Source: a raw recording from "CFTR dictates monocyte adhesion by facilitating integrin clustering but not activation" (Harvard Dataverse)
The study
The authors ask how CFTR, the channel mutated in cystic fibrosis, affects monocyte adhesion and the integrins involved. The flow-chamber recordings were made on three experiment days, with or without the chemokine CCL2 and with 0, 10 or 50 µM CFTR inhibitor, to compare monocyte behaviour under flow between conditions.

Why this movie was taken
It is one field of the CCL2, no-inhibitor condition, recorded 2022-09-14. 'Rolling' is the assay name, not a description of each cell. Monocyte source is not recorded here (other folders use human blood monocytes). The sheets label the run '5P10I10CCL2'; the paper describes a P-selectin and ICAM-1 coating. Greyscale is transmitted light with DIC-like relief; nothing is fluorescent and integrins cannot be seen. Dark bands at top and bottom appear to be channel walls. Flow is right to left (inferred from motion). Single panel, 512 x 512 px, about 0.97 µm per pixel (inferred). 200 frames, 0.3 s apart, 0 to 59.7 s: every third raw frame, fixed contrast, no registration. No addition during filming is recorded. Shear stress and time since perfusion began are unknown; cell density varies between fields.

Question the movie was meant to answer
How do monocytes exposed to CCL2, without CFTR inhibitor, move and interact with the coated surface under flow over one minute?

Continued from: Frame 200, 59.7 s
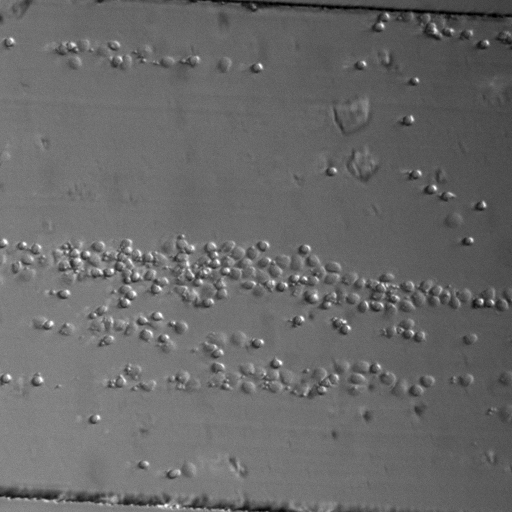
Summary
In other work, monocytes roll on P-selectin through PSGL-1, and CCL2 then helps activate β2 integrins that bind ICAM-1 and stop the cell (PMC13685610). Here the surface is already populated at 0 s, and most cells in the bands hold against flow through 59.7 s. Isolated round cells mostly creep at 1–4 µm/s, punctuated by surges, probably when bonds fail faster than they form. Some are lost: one of two rollers below the bands lurches at 14.7–15.6 s and is gone by 16.5 s. Others slow again, as at 33.6–34.2 s. A few arrest in view. An upper-lane cell rolls about 20 µm, stops at about 14 s and holds for 45 s, as does one below the main band's downstream end from about 12 s. Two newcomers lodge in a held cluster at the upper wall by 6.3 s and stay.

Loosely held cells move in groups from the first seconds. From 36.3 s, a clump at the main band's lower edge slides, stalls and slides again, joins a chain across the flow by 43.8 s, then bows apart by 46.5 s. Flattened cells beside or beneath the moving cells stay put. Contacts often delay cells without keeping them. Holding and rolling still coexist at 59.7 s.

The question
With CCL2 and uninhibited CFTR, monocytes show a mixture: many remain fixed, isolated cells roll slowly and unevenly, a few pass from rolling to arrest, and crowded cells slip, collide and re-attach. The movie answers how they move clearly, but how they interact with the coating only partly. Comparing 0.0, 19.2, 35.7, 48.6 and 59.7 s shows the lasting holders; 9–19 s shows arrest, 14.7–16.5 s loss, 33.6–34.2 s braking, and 36.3–46.5 s group slippage. Bonds and integrin state are invisible, and most holders arrived before filming. In one field filmed the same day without CCL2, nearly all cells roll and none looks flattened: about 7% of 3 s track segments are nearly still, against about 80% here and in a second CCL2 field. Moving cells average about 2 µm/s in each. CCL2 therefore goes with more holding and spreading, not with slower rolling, but this rests on one to two fields per condition and unknown perfusion time. The effect of CFTR needs the inhibitor conditions with CCL2, tracked across replicates.

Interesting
1. Bright, probably stacked cells slide past or over flattened cells that hold (1.2–3.6, 28.8–32.4, 38.7–44.1, 54.9–57.9 s). Adhesion may be layered, so counting every cell as substrate-bound could mislead. Clumps also move in the field without CCL2, so clumping itself need not come from CCL2. I am fairly sure of the motion, less of the stacking. Confocal or interference-reflection imaging, at lower cell density, would test it.

2. Touching neighbours can meet opposite fates: the upper-lane cell that arrests at about 14 s is passed by its follower, which rolls about 120 µm in the minute. Another roller below the bands travels about 177 µm at roughly 3 µm/s without arresting. Steady rolling despite CCL2 could reflect low CCR2, weak integrin activation or sparse ICAM-1. The motion is well supported; the cause is a guess. Tracking with CCR2 and active-integrin labels, or ICAM-1 blockade, would separate these.

3. Granules accompany many cells, and one remains in a roller's wake at 57.9–59.7 s. Platelets could provide P-selectin bridges; fragments are equally possible. Confidence is low. CD41 labelling and platelet depletion would test this.

